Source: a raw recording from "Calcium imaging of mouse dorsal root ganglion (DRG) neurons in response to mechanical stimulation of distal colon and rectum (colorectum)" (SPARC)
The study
Mouse colorectum, spinal nerves and attached DRGs are kept alive in warm Krebs solution. The colorectum is distended, sheared by fluid flow or exposed to chemicals while whole ganglia are imaged, to characterise colorectal afferents and map them across spinal levels.

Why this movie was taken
One of many recordings, not chosen for what it shows. It films an L6 DRG of mouse 20200828 (zymosan group; sex not given here). The stimulus, read from the file name, is probably graded distension, 15 to 60 mmHg; onset times are not recorded. VGLUT2 neurons express GCaMP6f (brighter when calcium rises); few ganglion neurons serve the colon. Widefield. Left: fluorescence, reduced in size. Right: same field, aligned, each spot's rise over baseline relative to its surroundings (black none, white 7%), lightly smoothed; it hides field-wide changes, and movement, focus shifts or debris can light it up. Rings or crescents during shifts are probably dust. One frame in 7 of 1225 kept (175), so brief events can be missed. No time stamps (complete recordings in the series last about 30 to 35 s); scale unknown.

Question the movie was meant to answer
Do any neurons in this ganglion change calcium during the recording, and if so which, when and for how long?

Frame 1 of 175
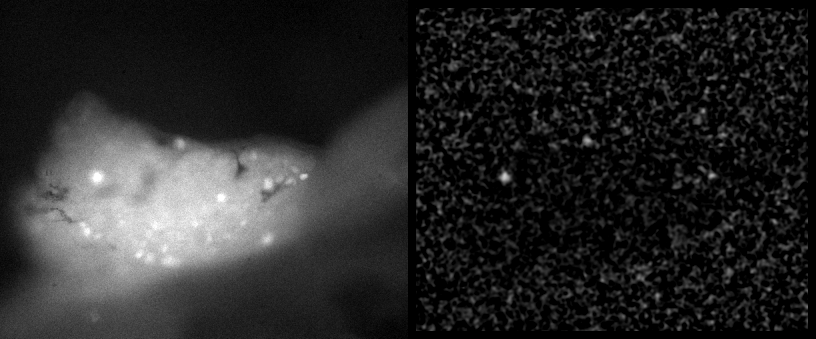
This is an L6 dorsal root ganglion, a cluster of sensory neuron cell bodies whose axons split, one branch running to peripheral tissue and the other to the spinal cord. VGLUT2 marks the glutamatergic majority, so GCaMP6f reports calcium in most of these somata, though only a few should serve the colorectum. When the gut wall stretches, mechanically gated channels in the endings depolarise them and spikes travel up the axon. Spikes that invade the soma open voltage-gated calcium channels; calcium enters, GCaMP6f brightens, then dims as pumps and buffers clear it. Probable graded distension would test which neurons respond and at what pressure; zymosan, an inflammatory irritant, can sensitise such afferents in other work.

At the start, most of the ganglion glows diffusely, as resting GCaMP6f and out-of-focus cells blend, with a scattering of brighter somata, which may have more indicator, higher resting calcium or poor health. One round, bright soma toward one end already sits above its own baseline, and a cell at the upper margin and a spot at the opposite tip do so more weakly. They may be spontaneously active or recovering from earlier activity, but bleaching of bright cells or a small shift could look the same. No stimulus response can be claimed yet.

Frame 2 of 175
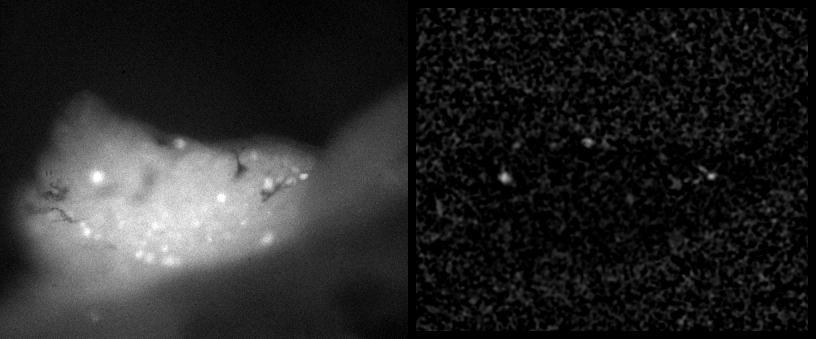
No new neuron clearly joins in over this interval, which is probably about a fifth of a second. The same three sites stay above baseline: the round bright soma, the cell at the upper margin and the small bright spot at the opposite tip. Persistence makes single-frame noise unlikely, but it does not show firing. Somatic calcium often takes hundreds of milliseconds or more to clear, so earlier spikes could still be decaying, and steady bleaching would look the same this early.

The tip spot stands out slightly more, now with a short streak and faint patches beside it. A neuron there may be gaining calcium, but these features lie among crowded bright spots and dark, branching structures, where a tiny tissue shift would also produce paired or elongated signals. It is therefore the least secure of the three. Most of the ganglion's neurons show no resolvable local rise, and nothing yet points to a response to distension.

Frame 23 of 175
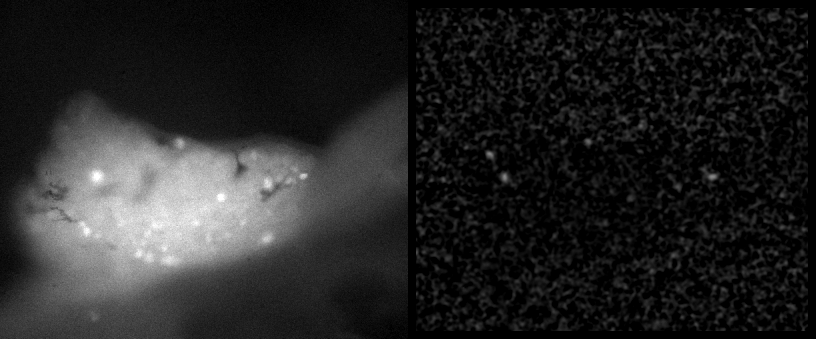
A neuron beside the round bright soma may be starting to gain calcium. Its site is quiet until about 0.4 s before the end, then a compact, soma-like rise builds there over the last two or three sampled moments, separate from the weak spot that flickers nearby. The raw image shows no conspicuous cell there, so this could be a dimmer or deeper neuron with low resting calcium, in which a few spikes would give a large fractional change. So few samples cannot yet exclude a passing particle. If spikes opened calcium channels, the rise should stay in place and fade over about a second or more.

The three earlier sites have persisted for roughly 4 s. The round soma and the upper-margin cell have weakened by about a third, and the tip site fluctuates and ends lower. The whole field also dims, and the ganglion shifts slightly about halfway through, so bleaching or focus explains this decline at least as well as calcium clearance after earlier activity. The rest of the ganglion shows no coordinated recruitment, and without an onset time the new rise cannot be tied to distension.

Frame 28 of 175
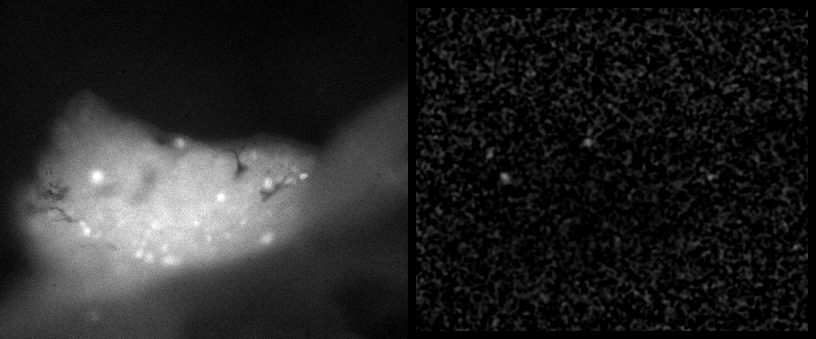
The candidate neuron beside the round bright soma partly clears its calcium, then gains a little more, over roughly 1 s. The signal stays in the same place, falls by about a third within 0.4 s, holds, and is rising again at the end without having reached background. That fits a small calcium load being pumped out and buffered while one or a few further spikes add to it, and it makes a drifting particle less likely. The trace is still weak, so the event remains tentative.

The upper-margin cell brightens for only about half a second late in the interval, after dimming first, so its earlier weakening was not one smooth decay. A spike or two could add calcium, but the flicker is brief and lies at a tissue edge, where a slight tilt or focus shift would look the same. The tip site dims by about a third over the same second while the round soma stays nearly steady. No wider group of neurons is recruited, so a distension response is still unsupported.

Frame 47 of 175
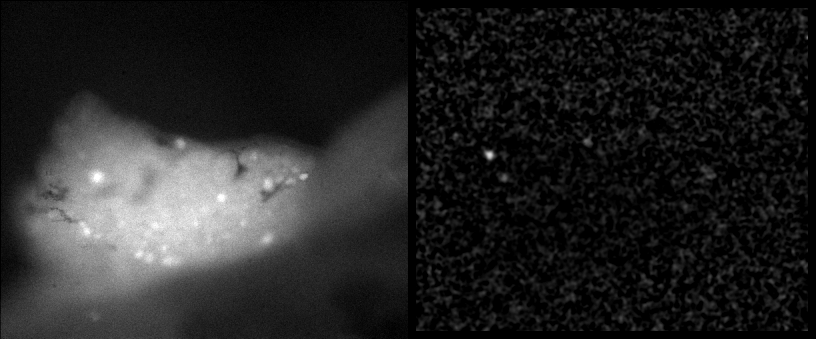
The neuron beside the round bright soma has fired again, and this second calcium response is larger than the first. After its first rise had nearly faded, calcium returned within about half a second at the same spot, fell by about half over the next second, then climbed to its strongest level so far, all over roughly 2 s. Pumps and buffers should clear one brief calcium load steadily, so two separate climbs suggest repeated bursts, the second adding calcium before the first was cleared. The earlier "tentative" label can be dropped: a recurring, soma-sized signal fixed in place is hard to explain by a particle.

The ganglion shifts slightly just as the first of these climbs begins, and the upper-margin cell and tip site lose brightness in the raw image then, so movement could touch that onset. The second and larger climb comes with no such shift and in a smooth area, so movement cannot drive the cell's response as a whole. No other neuron clearly joins it. It could be a colorectal afferent responding to distension or a spontaneously active neuron; without a stimulus time, the movie cannot distinguish them.

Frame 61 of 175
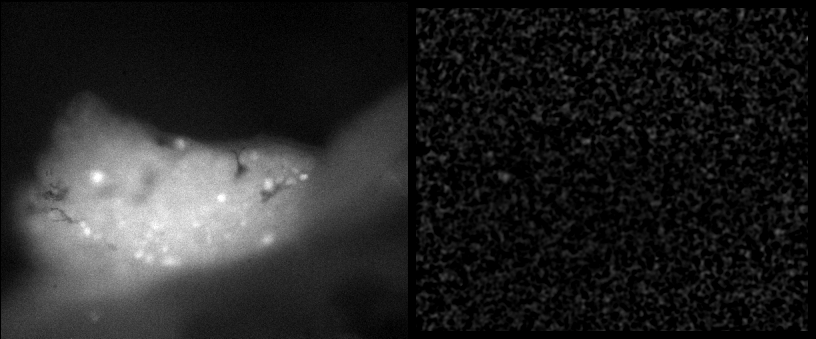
The neuron beside the round bright soma reaches its strongest calcium level early in this interval, then stops firing, or nearly so, and clears the load. Its rise stays strong for about 1 s, peaking about 0.6 s in, falls to roughly a quarter of that peak over the next second or so, and is a faint trace close to background flicker by the end. A plateau followed by a quick fall fits continued spiking that balanced calcium removal, then a sharp drop in spike rate that left pumps and buffers to win. This second response lasted roughly 5 s in all, longer than the first.

If the cell is a colorectal afferent, silence could mean that pressure was released or that its ending adapted to a held stretch; a spontaneous burst would end the same way.

The round soma and the upper-margin cell keep weak rises, while the tip site dims further, consistent with slow clearance, bleaching or small focus changes. Near the ganglion's upper peak, a weak, soma-sized patch rises above the local flicker for under 1 s as the first cell declines. A second neuron may have fired a spike or two there, but the rise is too small to be sure, so clear activity so far is confined to one cell.

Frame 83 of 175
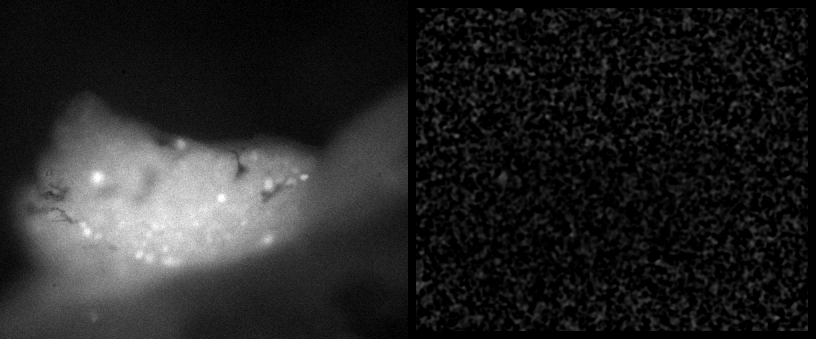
The ganglion is quiet over roughly 4 s, with no neuron showing a resolvable calcium rise. The neuron beside the round bright soma does not fire again detectably: its site stays within background flicker. This silence already appears longer than the pause between its two earlier events, so a short, regular firing rhythm looks less likely. Its calcium is probably back near rest, although isolated spikes could still go unseen, because each adds little calcium to the soma and out-of-focus glow dilutes the signal.

The round soma keeps only a faint trace that comes and goes from one sampled moment to the next, too close to noise to count as new firing. The upper-margin cell and tip site do not recover. The lack of recruitment fits either no effective stretch or a stretch below the threshold of the visible neurons; without pressure timing, the movie cannot separate these.

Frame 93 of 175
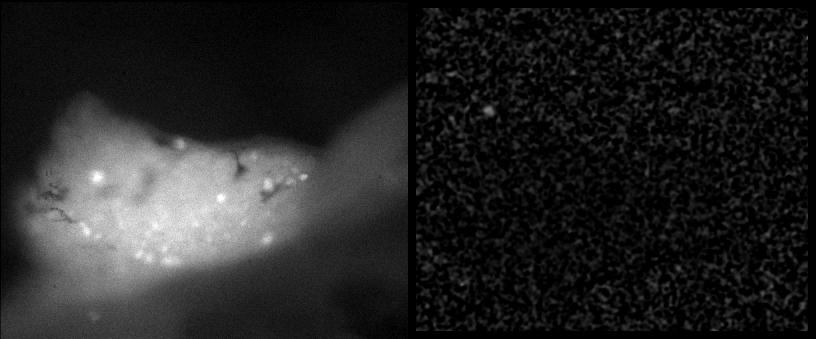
A neuron near the ganglion's upper peak, at the round soma's end, starts a calcium rise at the end of this roughly 2 s interval. Its site is quiet until about 0.6 s before the end, then brightens at each sampled moment from a faint patch to a compact, soma-sized rise. That fast onset fits spikes opening calcium channels faster than pumps and buffers can clear the load. The site lies four to five soma widths from the cell that fired twice before, so this is a different neuron, and it sits where a weak patch showed briefly earlier. The raw image shows no distinct cell there at rest. The ganglion jolts slightly just before the rise, but the spot lies in a smooth area where movement should create little signal. Persistence in place would support firing.

The round soma's weak trace flickers up briefly, then almost disappears into background, so its calcium or indicator signal is still declining. The neuron that fired earlier stays quiet and no other joins. A single cell rising alone could be a colorectal afferent reaching threshold or spontaneous activity, and the unknown stimulus timing leaves both open.

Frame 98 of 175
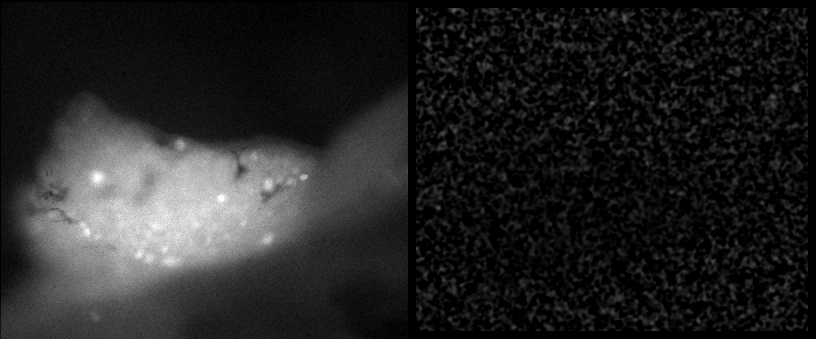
The neuron near the ganglion's upper peak is clearing its calcium rise after what was probably one spike or a very short burst. Its signal stays in place and fades at every sampled moment, losing half its size in about 0.6 s and reaching background flicker at about 1 s, with no rebound. An abrupt onset followed by steady fading is what pumps and buffers would produce once spikes stop adding calcium, and holding position while fading makes a passing particle unlikely. In other work in this preparation, GCaMP6f resolves single action potentials in these somata at low firing rates (PMC6513768), so a load this small is plausible for one or a few spikes.

This event lasted roughly 1.5 s above background, far shorter than the roughly 5 s response of the cell beside the round soma, and it had no plateau, so firing was apparently not sustained. An afferent that fires only as stretch changes could do this, but so could an isolated spontaneous discharge. No other neuron joins, and the round soma keeps only a trace at the level of flicker, so the ganglion returns to quiet.

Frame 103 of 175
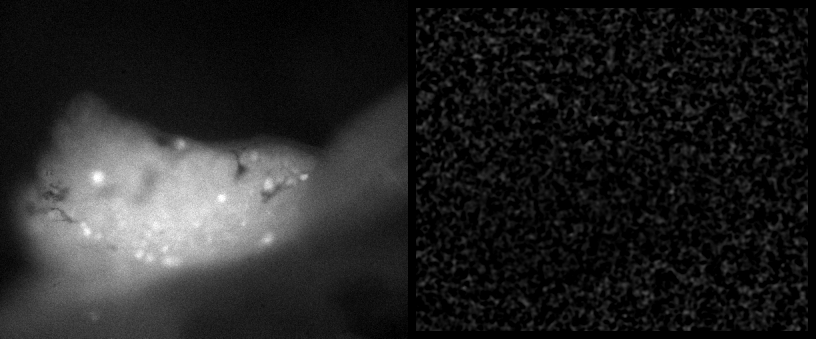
The ganglion stays quiet over about 1 s, and no neuron shows a new calcium rise that can be resolved. The neuron near the upper peak does not fire again detectably: its last trace merges into background flicker, so its calcium is probably close to rest. That supports a single short discharge rather than the start of a burst like the earlier, longer event. The round soma also stays within background.

At the crowded tip, a very small, weak point recurs in the same place from about 0.2 s into the interval. It is smaller than the soma-sized rises seen before and lies where bright spots meet a dark branching structure, so a tiny tissue or focus shift is more likely than spiking, though a slight calcium rise cannot be excluded. With no other neuron recruited, there is still no sign of a distension response.

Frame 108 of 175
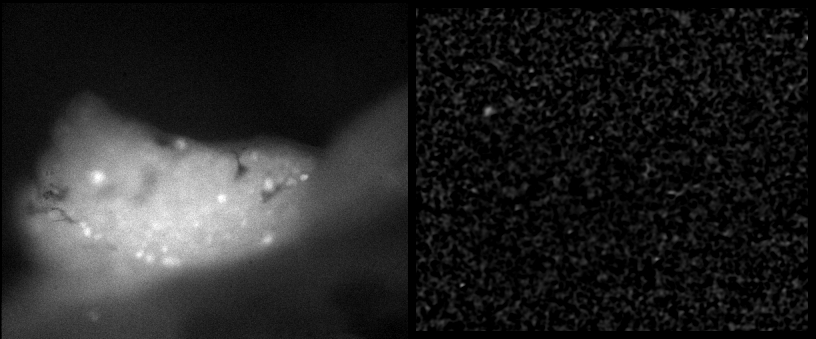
The neuron near the ganglion's upper peak has probably fired again. Its site stays in background flicker for about 0.8 s, then a compact, soma-sized rise appears within a single sampled step of roughly 0.2 s. That speed fits spikes opening voltage-gated calcium channels, and the dark gap beforehand suggests a new calcium load rather than a lingering one. It comes about 3 s after this site's previous onset, so this may be a cell firing brief, separated discharges, either spontaneously or as stretch changes.

A few pinpoint signals and a short streak at the crowded tip appear one sample earlier and stay on, and the image also shifts slightly then, so they are probably movement. The neuron's rise begins after that shift, in a smooth area without bright spots, so movement explains it less well. Still, it is one clear sample; fading in place would support firing. No other neuron joins convincingly.

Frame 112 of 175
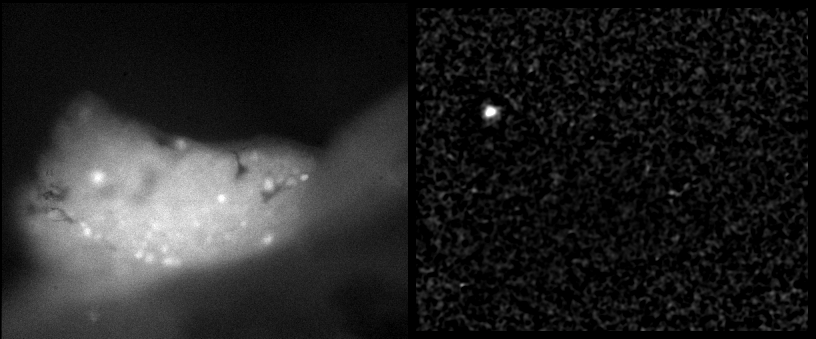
The neuron near the ganglion's upper peak is firing in earnest and accumulating calcium. Its rise strengthens at every sampled moment for about 0.8 s, passing the 7% ceiling of the display after about 0.4 s; its bright core and surrounding halo then still widen slightly, so calcium is probably still climbing. A single spike should give a quick rise and then decay, as this site's previous event did. A continued climb instead suggests a train of spikes, each opening calcium channels before pumps and buffers clear the last load. The signal is fixed and soma-sized, so it is almost certainly a neuron, and my suggestion of brief, separated discharges no longer fits.

A colorectal afferent held above its pressure threshold could fire this way, with the earlier short event near threshold, but a spontaneous burst could too. The tip's weak streak barely changes and no other neuron joins, so neither tissue movement nor ganglion-wide activation explains the rise.

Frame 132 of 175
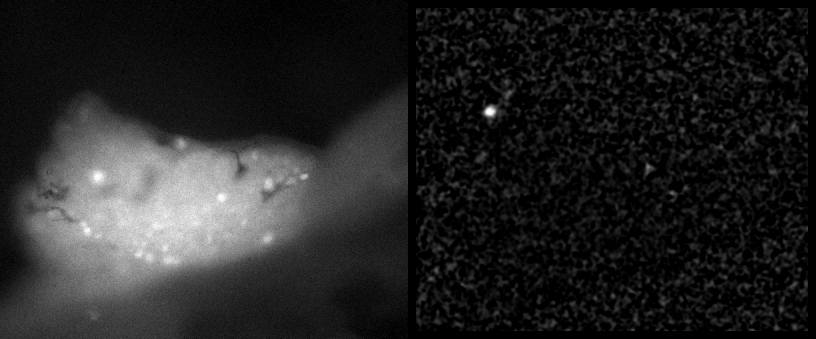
The neuron near the ganglion's upper peak keeps its calcium high for roughly 4 s and begins to lose it only gradually. Its soma stays in place, with a core above the display ceiling through most of this time; in the unclipped raw signal it holds a plateau roughly 25% above its resting level for about 2.5 s, then falls by about a third by the end. Its earlier small rise cleared within about 1 s, so continued spiking probably sustains this one, now slowing as pumps and buffers gain ground. A large load can also clear slowly, as mitochondria take up calcium and release it.

Slowly adapting colorectal afferents fire through a held stretch in other work, and this time course would suit one, but prolonged spontaneous firing remains possible. A faint patch beside the soma at the end is too brief to call a second neuron. The weak forked signal elsewhere follows a dark branching structure, probably a vessel, so slight movement explains it better than calcium; the tissue jolts again just before the end. No other neuron is clearly recruited.

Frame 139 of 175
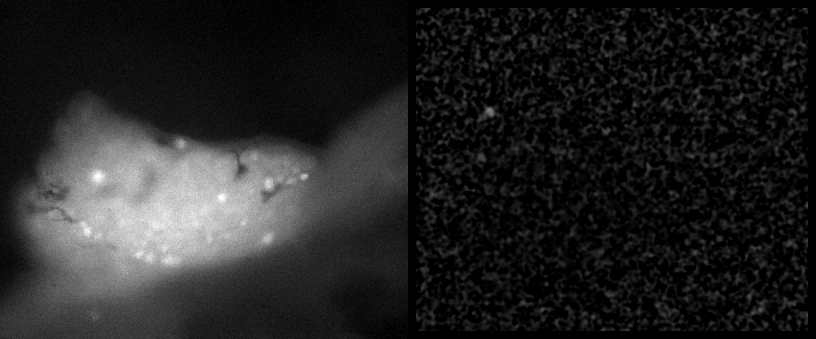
The neuron near the ganglion's upper peak has stopped firing, or nearly so, and is clearing the calcium from its long discharge. Its rise shrinks in place at every sampled moment over about 1.4 s, from a bright, compact core to a weak but clear patch about as strong as its first short event, with no rebound. After roughly 4 s near the ceiling, this faster fall suggests that spikes had been topping up calcium and that pumps and buffers are now winning. The load still clears about twice as slowly as the earlier small one, so a few residual spikes, or calcium slowly released by mitochondria, may be stretching the tail. The whole event has lasted about 6 s and is not yet over.

Release of pressure or adaptation of a stretched ending could silence a colorectal afferent this way, but a spontaneous burst could end identically. The patch beside the soma and the forked signal along the probable vessel both fade, so neither gains support as neuronal activity. No other neuron is clearly recruited.

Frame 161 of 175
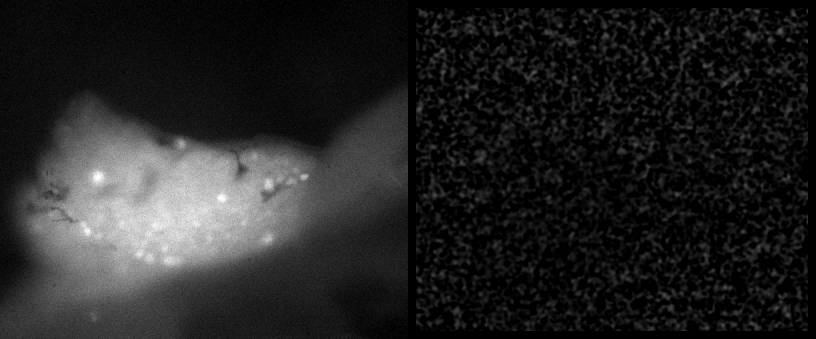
The neuron near the ganglion's upper peak clears the rest of its long discharge, then fires once more, briefly. Only a faint trace remains after about 0.8 s, and by about 1.4 s it is lost in background. A compact rise then returns in the same place by about 2.2 s, weakens over the next 0.8 s and is gone by the end of this roughly 4.4 s interval. The dark gap points to fresh calcium entry from one or a few spikes, not slow clearance of the old load. Its small size and lack of a plateau resemble the cell's first short event.

If this is a colorectal afferent, it could be an isolated discharge near threshold as pressure falls or the gut wall contracts. That is a guess, and irregular spontaneous firing fits equally well. A weak patch near the round soma barely exceeds background, so no second neuron is clearly recruited.

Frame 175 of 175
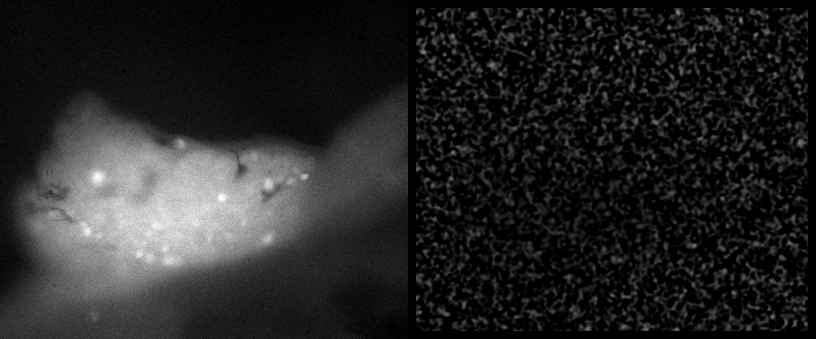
The neuron near the ganglion's upper peak fires briefly once more before the recording ends. Its site is lost in background for about the first 1.4 s. A compact, soma-sized rise then builds there over about 0.6 s, peaks about 2 s into the interval and fades in place over the next 0.6 s, close to flicker by the end. It is about as strong as the cell's first short event and has the same shape, a quick climb and steady fading without a plateau, so one or a few spikes adding a small calcium load explain it well. Flicker is stronger across the whole field at the very last moment, so complete clearance cannot be confirmed.

No other neuron is recruited. Across the recording, activity is sparse and intermittent, with brief events of roughly 1 to 2.5 s and longer responses of roughly 5 and 8 s, in two neurons several soma widths apart. A stretch-sensitive colorectal afferent could fire this way, and so could a spontaneously active neuron; without pressure timing, the movie shows activity but not its cause.

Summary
Spikes from a DRG neuron's ending invade its soma, open voltage-gated calcium channels and brighten GCaMP6f; pumps and buffers then clear the calcium. Times are estimates, assuming about 0.2 s per kept frame. At the start, only a round bright soma and two weaker sites sat above baseline; they mostly faded as the field bleached and the tissue shifted. A neuron beside the round soma rose at about 4 s for about 2 s, then more strongly in two climbs from about 7 s, peaking near 10 s and nearly gone by 12 s. Near the upper peak, a second neuron four to five soma widths away may have risen very weakly around 9 to 11 s. It gave a short event at about 18 s and began a much larger discharge at about 21 s. That discharge stayed near or above the display ceiling for about 4 s (about 25% in the raw signal) and cleared by about 29 s. Similar small events followed at about 30 and 34 s. The rest of the ganglion showed no clear recruitment.

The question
The movie answers this partly. Two neurons very probably change calcium. The cell beside the round soma does so at frames 22 to 32 and about 36 to 61 (peak near 50). The cell near the upper peak does so at frames 90 to 98, 107 to about 146 (above the ceiling by 112), about 147 to 160 and 169 to 175, with a doubtful weak rise around 43 to 56. Durations run from about 1 s to about 8 s. Skipped frames hide brief events, and field-wide changes are removed. No response can be firmly assigned to distension, because pressure was not recorded.

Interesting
1. The large discharge begins just as the ganglion jolts, at frames 106 to 107, and starts its faster fall after another jolt at frame 131, about 5 s later. Earlier work in this preparation held each pressure step for 5 s (PMC6513768), and two other L6 distension recordings show a dust-type disturbance over nearly the same frames. In a second recording of this ganglion, the same neuron gave a brief rise then too. A pressure step may therefore have moved the tissue and driven the cell, but this is a guess; the later small events came without a jolt. Synchronised pressure records and unstimulated recordings would test it.

2. The two neurons' clear responses did not overlap, and each gave a small event before a larger one. They could have different pressure thresholds or adaptation rates, or fire independently by chance. I am sure of the separation and unsure of the cause. Slow pressure ramps with nerve or patch recording, then a smooth-muscle relaxant, would help.

3. Neither active neuron stood out at rest, while the brightest somata showed no convincing new firing. Bright cells may be overloaded with indicator or unhealthy, but high baseline also shrinks their fractional change, and many may not serve the gut. The pattern is moderately clear; its meaning is uncertain. Viability dye, a depolarising potassium challenge and retrograde tracing from the colon would separate these.

